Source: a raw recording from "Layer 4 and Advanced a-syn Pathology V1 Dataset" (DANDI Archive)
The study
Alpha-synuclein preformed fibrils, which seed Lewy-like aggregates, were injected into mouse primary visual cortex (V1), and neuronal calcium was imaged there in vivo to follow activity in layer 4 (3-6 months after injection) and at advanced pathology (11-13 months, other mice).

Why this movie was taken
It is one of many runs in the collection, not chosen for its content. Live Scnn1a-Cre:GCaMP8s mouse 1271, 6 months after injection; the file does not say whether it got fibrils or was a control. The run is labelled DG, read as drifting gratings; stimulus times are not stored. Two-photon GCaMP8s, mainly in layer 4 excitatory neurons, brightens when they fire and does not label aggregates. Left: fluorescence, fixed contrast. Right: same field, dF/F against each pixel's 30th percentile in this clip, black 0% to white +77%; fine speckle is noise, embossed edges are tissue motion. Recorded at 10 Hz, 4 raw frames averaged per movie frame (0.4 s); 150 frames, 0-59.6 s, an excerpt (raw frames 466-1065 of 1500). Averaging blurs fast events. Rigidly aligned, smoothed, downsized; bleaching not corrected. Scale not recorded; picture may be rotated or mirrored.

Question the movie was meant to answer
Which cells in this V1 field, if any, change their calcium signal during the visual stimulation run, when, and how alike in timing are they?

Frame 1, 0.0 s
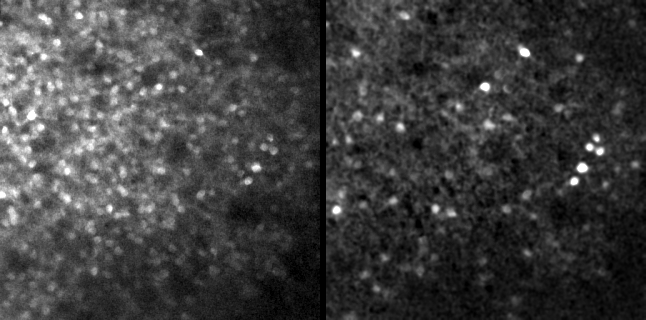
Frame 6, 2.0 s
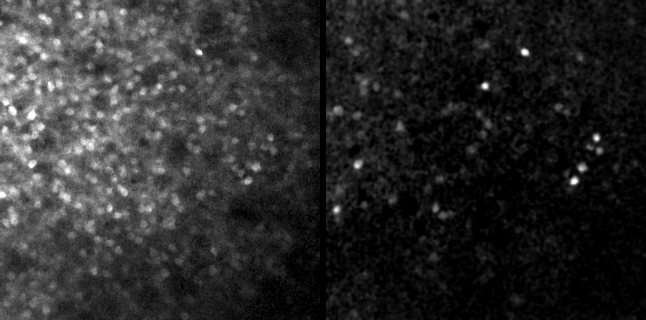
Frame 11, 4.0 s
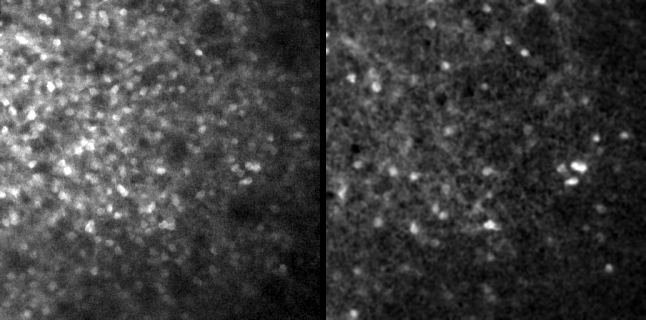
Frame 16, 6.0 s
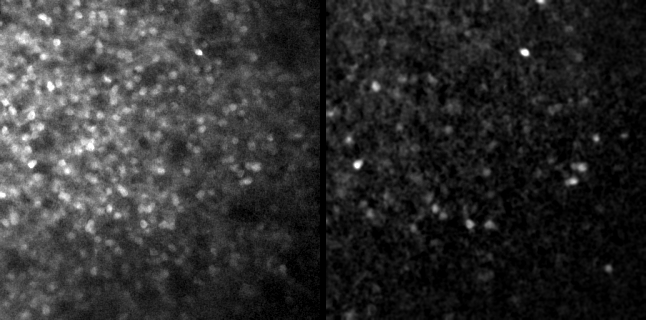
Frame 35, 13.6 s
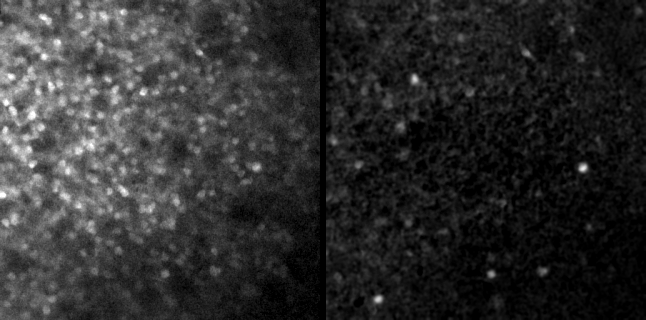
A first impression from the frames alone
Cells may join volleys in epochs lasting several cycles rather than at scattered times. Following positions across the sheets, several neurons recur in neighbouring cycles and then drop out. The mid-field cell is lit at 21.2, 24.0-25.6 and 28.8-29.6 s, after an earlier appearance at 4.0-4.8 s. The left member of the dense-side pair that is bright at 51.6 s is also lit at 31.6, 34.0-37.2, 38.8 and 40.8 s. The sparse-region group is active mainly before about 24 s. Orientation tuning with shuffled gratings predicts scattered participation; runs of consecutive cycles would instead suggest slow excitability, adaptation, state or focus drift. These cells were picked by eye, so this is a hypothesis from selected examples.

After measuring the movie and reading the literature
Cells stay bright across cycles; repeated recruitment unproven
Cells in this mouse visual cortex movie stay bright over neighbouring 4-second cycles more than chance, but fresh rises are not detectably clustered, so much of the pattern is probably slow signals outlasting a cycle rather than cells being recruited again and again.

What could not be tested comes first. Stimulus order, axial position and treatment are not stored, so same-grating comparison, focus regression and any disease claim are impossible. One test I had relied on, reordering event segments within cells, failed its control: cells built wholly from repeated fresh rises would still look about 73% persistent. It is not used as evidence.

The seen part is firm. Volleys recur every 4 s. A cell bright in one cycle is bright in the next with probability 0.47, against 0.15 otherwise; 129 of 173 eligible cells have at least one run (149 runs), twice the adjacency expected when each cell's and each cycle's totals are kept. It holds on dense and sparse sides and without the first four cycles. It was not only an effect of picking cells by eye.

Fresh rises behave differently. They occur in adjacent cycles 1.07-1.09 times as often as chance (183 cells, not significant) and 1.08 times at a stricter threshold (84 cells). In simulations using this movie's noise, a fifth of cells recruited in epochs would be seen in nearly every run; a tenth would be seen about half the time. So widespread epochs of fresh recruitment are disfavoured, while a minority remains possible.

Evidence against a pure persistence reading is also real. A later rise occurs in 85 of 149 runs at a lenient threshold and 53 at a strict one. The within-cycle amplitude has lag-1 correlation 0.11, above its shuffle. Simulated tails alone reach a brightness ratio of 1.66, short of 2.04, and deconvolution leaves 1.68. The mid-field cell rises in three consecutive volleys. The left pair cell, in contrast, has one plateau, and the sparse group mainly decays from an early high state with some later rises.

All five other movies show brightness runs; one shows clear fresh-rise clustering, with drifting focus.

Processing can contribute. Averaging four frames merges bursts, and the 59.6 s excerpt catches only 15 cycles and begins during activity. Display dF/F was not used for traces; rigid alignment left under 1 px, and focus was stable. Averaging cannot by itself create tails lasting many seconds.

The nearest opened work, jGCaMP8 imaging in V1, measures decay after gratings but not cycle runs; a fibril study found unchanged decay. My reading, at 0.6, is that signal persistence is the larger contributor. Sustained firing, buffering and unresolved bursts remain untested mechanisms.

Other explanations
1. Cell-specific slow excitability or state giving repeated fresh volleys. For: mid-field cell; 14/173 cells with at least 3 consecutive rises at 3 sd (1 at 4 sd; no null), later rises in 36-57% of runs, level ratio above simulated tails. Against: fresh-rise ratio 1.07-1.09, not significant; 20% or more disfavoured. As larger contributor 0.15; in up to about 10% of cells 0.4.
2. Stimulus order (similar gratings in succession). For: order unknown, so any single run fits. Against: no reproducible lag structure in the cycle similarity or rises (isolated lags of z 2-3 changed with binning). 0.12.
3. Slow local background, neuropil or baseline change not fully removed by the ring subtraction, including slow brain state. Not separately tested; 0.08.
4. Focus drift. For: present in three other movies (lag-14 correlation 0.954-0.970). Against here: 0.982, outlines stay. 0.05.
5. Selection by eye: excluded for brightness (z 17); possible for fresh rises.
6. Start-of-clip high state: without the first four cycles lag-1 is still 0.22 against -0.10.

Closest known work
Nearest opened: PMC10060165 (passages): jGCaMP8 in mouse V1 layer 2/3 with drifting gratings, half-decay after the stimulus; same indicator family and stimulus, but virus, lightly anaesthetised, no cycle-run analysis.
PMC8643497 (passages): fibril-seeded mice, GCaMP6s, somatosensory layer 2/3; transient decay unchanged, whisking-linked correlations raised; same model type, different area and injection site, no run analysis.
PMC8397750 (passages): V1 responses vary in gain between trials and weeks; longer time scale.
PMC4534383 (opened, but the searched slow-timescale words had no match; abstract only read): shared gain and offset variability.
Abstract only: PMC7728401 (evoked and spontaneous activity must be separated given slow calcium indicators, mouse visual cortex; closest statement of the confound), PMC11076042 (model of slow excitability and drift).
Left as new: only a count of brightness runs in this dataset; no new mechanism.

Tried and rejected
Segment permutation as proof of persistence: rejected after its control. Power from moving entries in the binary onset table was optimistic because it treats noise rises as real; replaced by waveform simulation. The simulations in checks placed events on the bin edge (no-epoch ratio about 0.8), so their onset ratios are not used; corrected in a check. The 'share' control in a check has the same event placement but its conclusion (wholly epoch-like cells still give a 73% share) is conservative. Whole-field motion and focus drift rejected for this movie. Bins starting at 4 s multiples split volleys, so trough-aligned bins were used; a check used the former. In a check the within-cycle evoked amplitude, which shares noise and tails with the level, also had lag-1 0.11 (p<0.002), a measurement against my reading. Fall events used as a noise reference: 148 falls against 312 rises, so a sizeable fraction of weak rises may be noise. A check failed and was rerun as a check.

